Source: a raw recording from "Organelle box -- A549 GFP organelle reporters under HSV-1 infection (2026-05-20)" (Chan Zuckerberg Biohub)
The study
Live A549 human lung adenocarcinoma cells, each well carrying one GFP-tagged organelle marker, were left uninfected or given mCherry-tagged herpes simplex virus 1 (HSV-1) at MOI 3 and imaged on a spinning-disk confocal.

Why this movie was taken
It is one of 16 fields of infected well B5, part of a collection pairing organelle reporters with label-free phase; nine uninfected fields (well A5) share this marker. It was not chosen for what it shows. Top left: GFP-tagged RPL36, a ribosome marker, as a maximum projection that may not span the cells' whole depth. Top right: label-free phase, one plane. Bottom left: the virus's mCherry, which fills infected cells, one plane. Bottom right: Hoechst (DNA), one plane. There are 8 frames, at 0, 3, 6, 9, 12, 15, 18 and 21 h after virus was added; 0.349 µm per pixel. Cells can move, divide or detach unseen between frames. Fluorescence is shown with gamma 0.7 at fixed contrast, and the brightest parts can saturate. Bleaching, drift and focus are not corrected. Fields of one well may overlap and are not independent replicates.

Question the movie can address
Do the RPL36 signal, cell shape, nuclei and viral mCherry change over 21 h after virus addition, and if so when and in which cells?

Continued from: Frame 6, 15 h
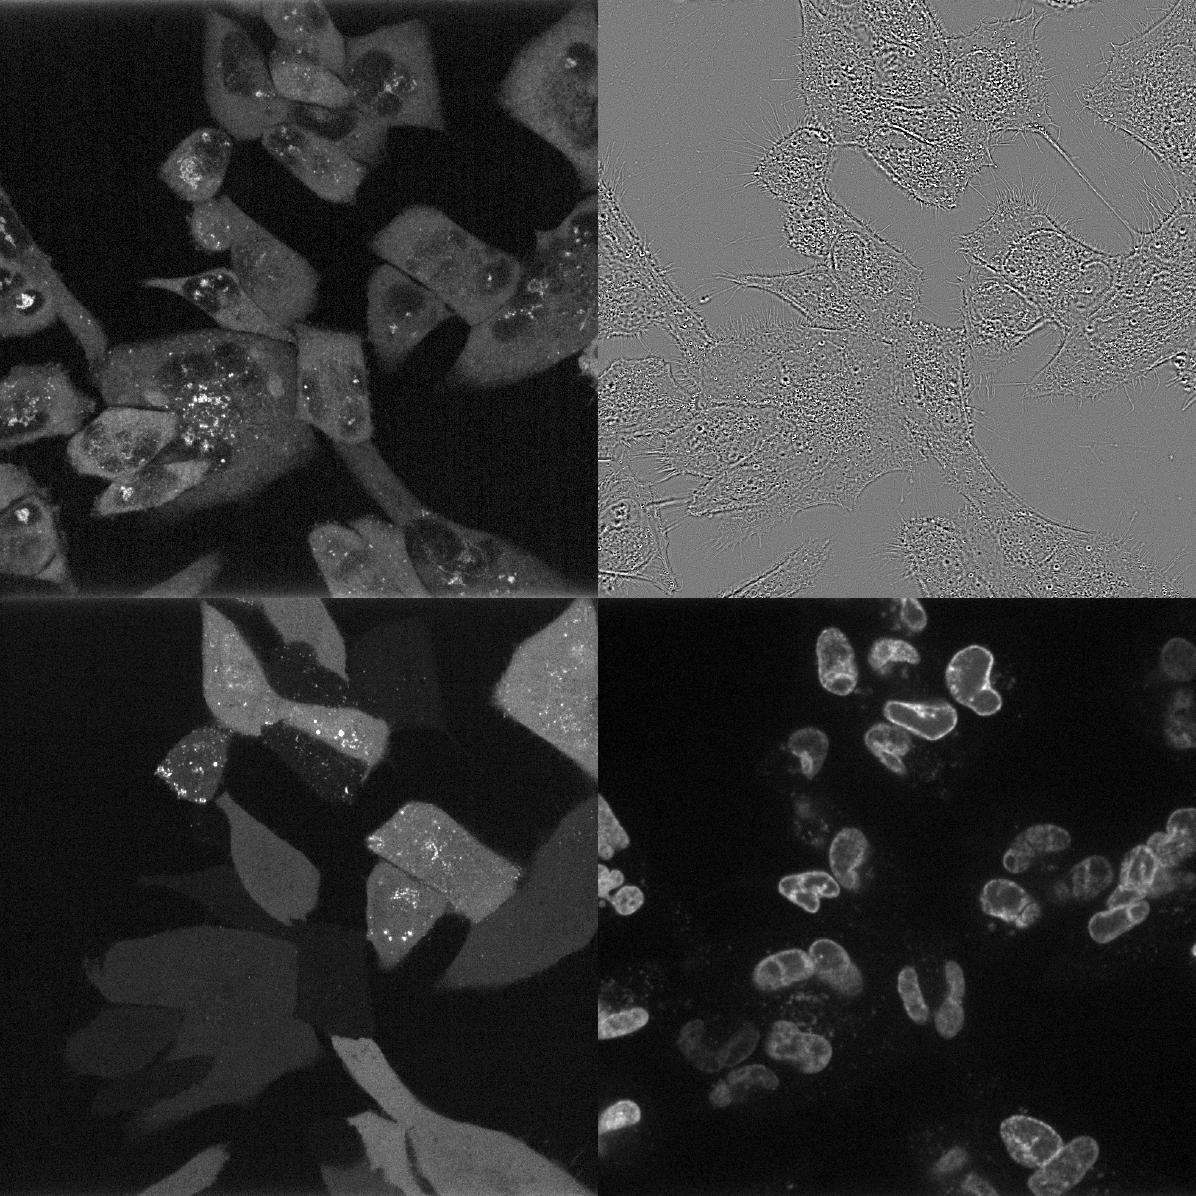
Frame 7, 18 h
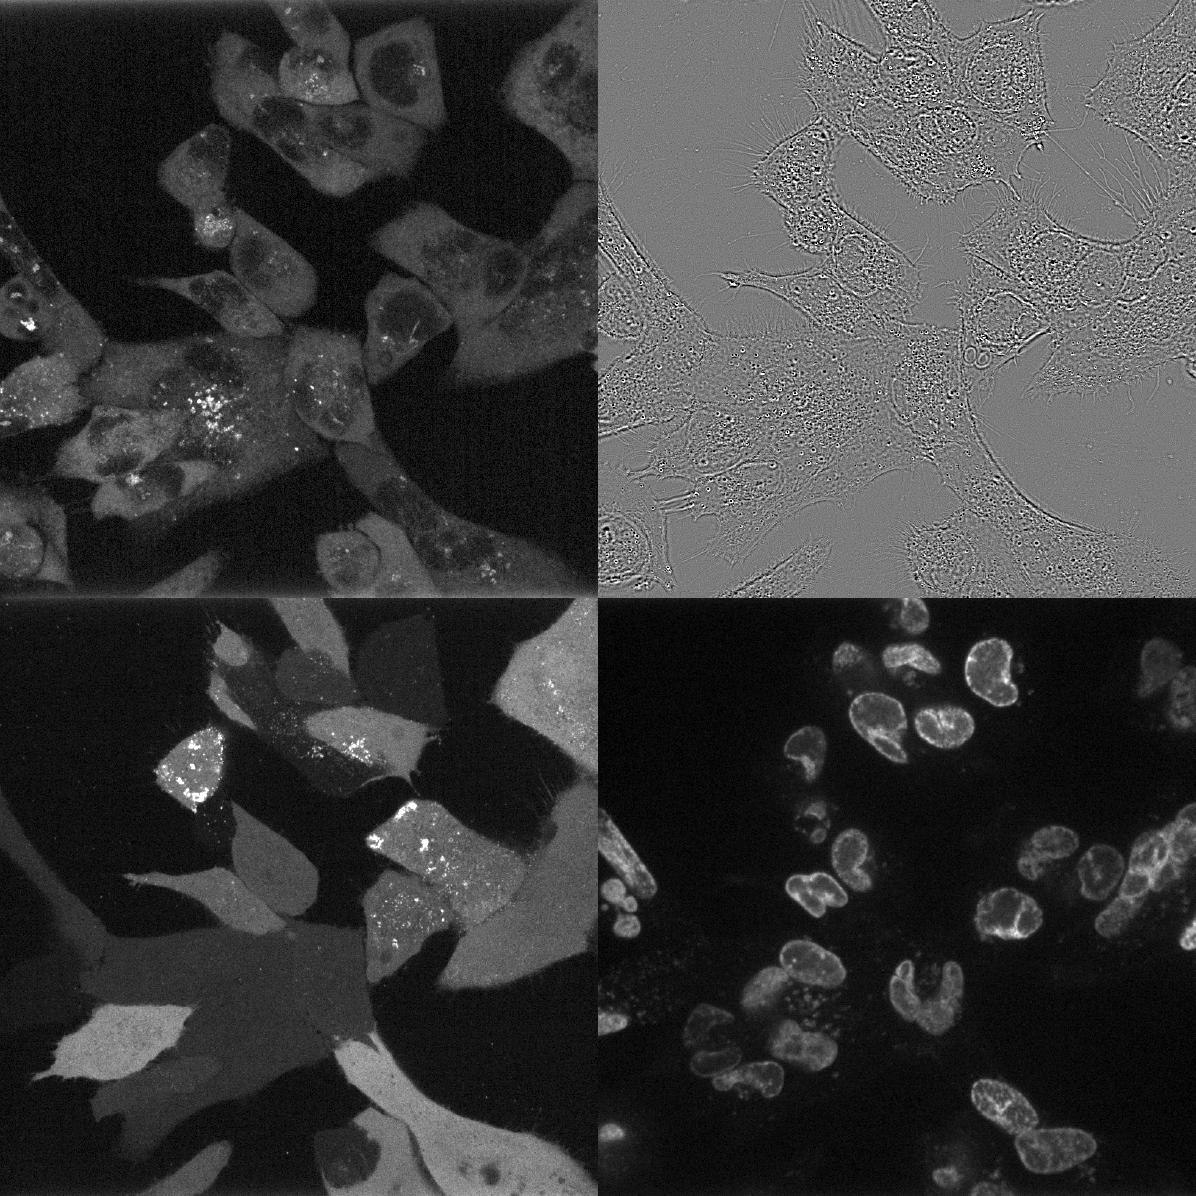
Infection is reaching late adopters as ribosome assembly fails almost everywhere. mCherry rises sharply in one cell bordering the granule-rich territory and in the spindle cell above it, and appears in the left-edge cells. Intense nucleolar RPL36 now persists clearly only at the left edge; the lower-left cell has lost most of it. Many nuclei stand out as RPL36-poor voids within filled cytoplasm, so the existing ribosome pool still outlasts new assembly.

The bright mCherry clusters enlarge in the small angular cell below the upper group and in the upper cell of the pair across the gap, some at cell corners. Faint mCherry specks also become common on bare substrate, about five times denser than at 15 h, perhaps shed virus particles, vesicles or cell debris. A shrunken rounded cell beside the small angular one has broken-up DNA and granular RPL36, so it is probably dying; its mCherry is barely visible.

The central cell's Hoechst-stained halves now join as a U. One folded nucleus or two touching nuclei could give this shape; its in-plane Hoechst signal is about that of both 12 h nuclei combined, so two remain likely. Its mCherry now matches the granule-rich territory, but RPL36 still outlines it, leaving fusion and overlap unresolved. In the upper group, a bright cell is reduced to marginal patches, probably through displacement or overlap as nuclei rearrange.

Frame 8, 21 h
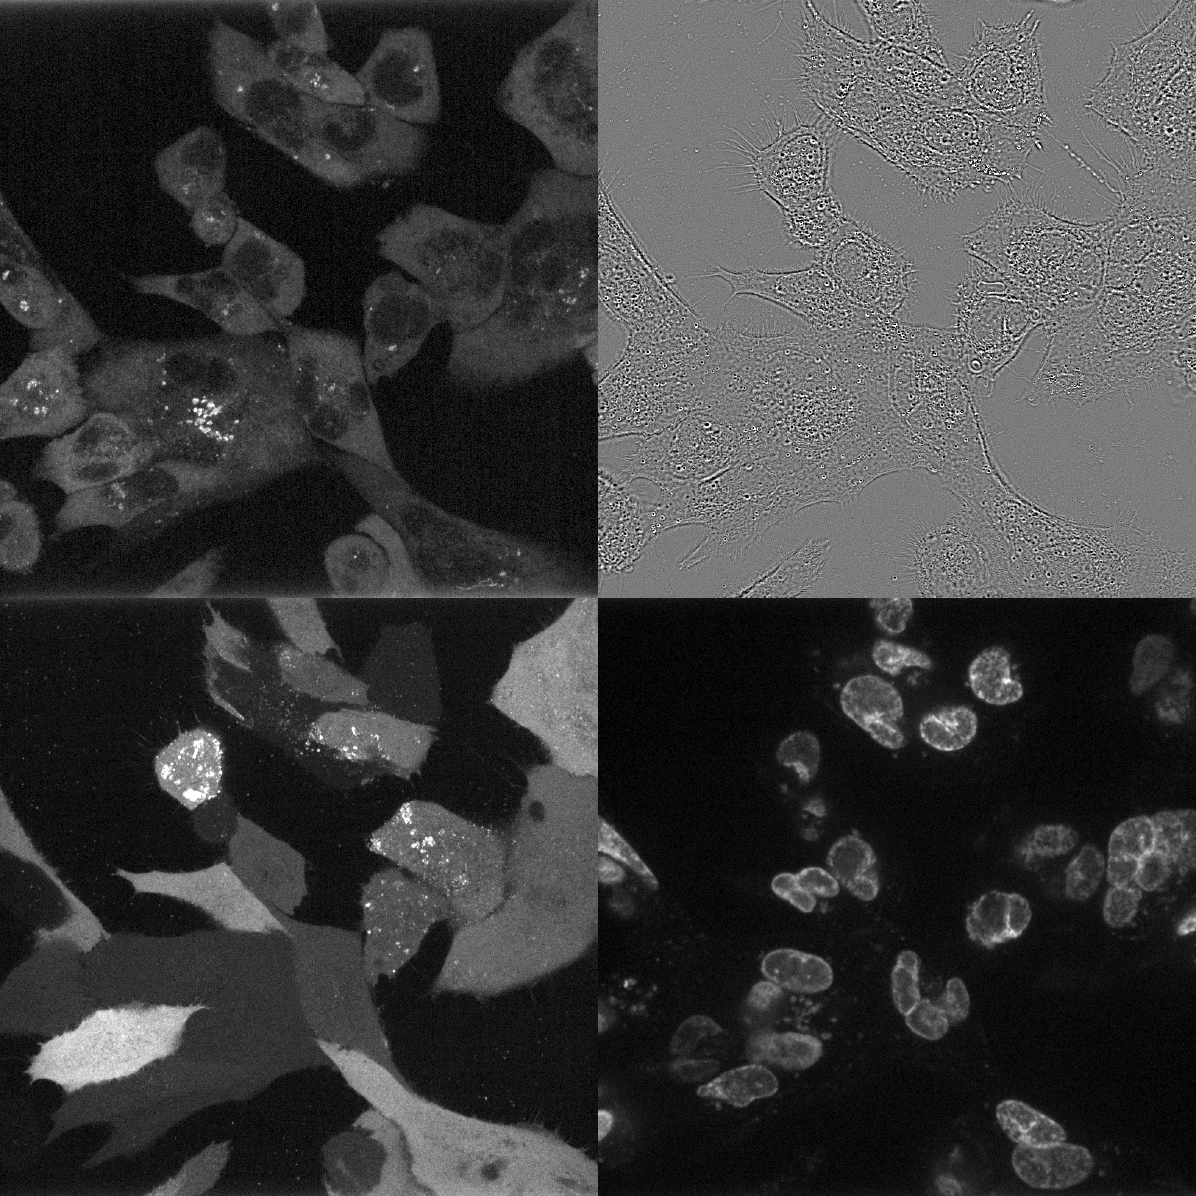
The late adopters are still ramping up viral expression while the early positives change little. mCherry climbs again in the cell bordering the granule-rich territory, now the brightest cytoplasm seen, in the spindle cell and at the left edge, and strengthens slightly in the small, probably dying rounded cell. The small angular cell above it adds to its bright clusters. mCherry specks on bare substrate are nearly three times denser than at 18 h, as expected if infected cells shed particles, vesicles or debris.

The central cell's mCherry now exceeds that of the granule-rich territory across a sharp boundary. Freely diffusing protein would even out after fusion, so these are probably separate cells, and their match at 18 h was coincidental. Within the granule-rich territory mCherry stays even around its three nuclei, and at the right, crowded, rim-stained nuclei still share one mCherry territory, keeping fusion plausible in both.

The central U has become several rimmed lobes, through further folding or because touching nuclei separate in the imaged plane. The left edge's intense nucleolar RPL36 has shrunk to small spots, while cytoplasmic RPL36 persists, so ribosome assembly probably keeps failing before the existing pool is lost. Most cells remain attached at 21 h without general rounding, yet they cover only about 45% of the field, whereas uninfected fields have filled to about 90% and keep nucleolar RPL36. Imaging stress or bleaching alone therefore cannot explain the decline.

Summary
A549 cells make RPL36 in the cytoplasm, assemble it into large ribosomal subunits in nucleoli and export these for translation. HSV-1 depends on those ribosomes while taking over the nucleus. At 0–3 h, cells were spread, with nucleolar and cytoplasmic RPL36 and no cell-filling mCherry. By 6 h, many had retracted and nuclei had folded, while mCherry was barely above background in just two cells, both with weak nucleoli. mCherry plainly filled a few cells by 9 h, more at 12 h and most by 15 h; some ramped up only at 18–21 h. One mCherry-negative cell probably divided between 6 and 9 h. From 9 h, and widely by 12–15 h, DNA moved to nuclear rims and partitions, probably displaced by replication compartments. Nucleolar RPL36 weakened cell by cell until mostly small spots remained at 21 h. Cytoplasmic RPL36 persisted, falling by about a quarter, while mCherry kept rising in late cells, consistent with continued translation by existing ribosomes. In other work HSV-1 pulls ribosome-assembly factors out of nucleoli and lowers ribosome supply (PMC12204162), although ribosomal protein synthesis can persist (PMC6562653), so failed assembly explains the loss better than lost RPL36 synthesis. mCherry specks spread over bare substrate at 18–21 h. Most cells stayed attached.

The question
Yes, with limits. All four features change: shape by 6 h, before plain mCherry; mCherry faintly at 6 h in two cells and clearly from 9 h, asynchronously; nuclear rims from 9 h, clearest at 12–15 h; nucleolar RPL36 loss from 6–9 h in the earliest positives, then almost everywhere by 18–21 h. Cell cover fell from about 76% to 45% of the field, while two uninfected fields rose from about 60–70% to 90%. Their nuclei nearly doubled in number, whereas nuclei here did not increase. Uninfected nucleoli stayed strong and cytoplasmic RPL36 fell by 15% or less, so imaging or bleaching does not explain the main changes. A second infected field behaved similarly. At 12 h, several mCherry-negative cells kept strong nucleoli beside weakened positives, which links RPL36 loss to infection cell by cell, though some positives also kept strong nucleoli. Each condition is one well, cell tracking across 3 h gaps is uncertain, and thickness affects RPL36 brightness.

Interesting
1. Reporter level and nuclear remodelling are uncoupled. One upper-group cell had rimmed chromatin at 12 h and dim mCherry still at 21 h, while the cell bordering the granule-rich territory rose from faint at 15 h to the brightest cytoplasm measured. Viral promoter output or cell volume may differ. Confidence is moderate; test with frequent imaging plus ICP4 and ICP8 staining.

2. Cells retracted at 6 h, before most showed any mCherry, while uninfected cells kept spreading. Early viral proteins, virus entry or factors in the inoculum could act on adhesion or contractility. Confidence is high that retraction accompanies infection and low for its cause; compare UV-inactivated virus, mock inoculum and expression blockers. Bright nucleoli at 3–6 h, by contrast, also occurred in uninfected fields.

3. Infected cells may sometimes fuse. The granule-rich territory kept even mCherry around three nuclei from 12 to 21 h, and crowded, rimmed nuclei shared one territory at the right, whereas the central cell kept a sharp mCherry boundary. Confidence is low because cells may overlap; test with membrane labelling, two-colour cell mixing and photobleaching across the territory.

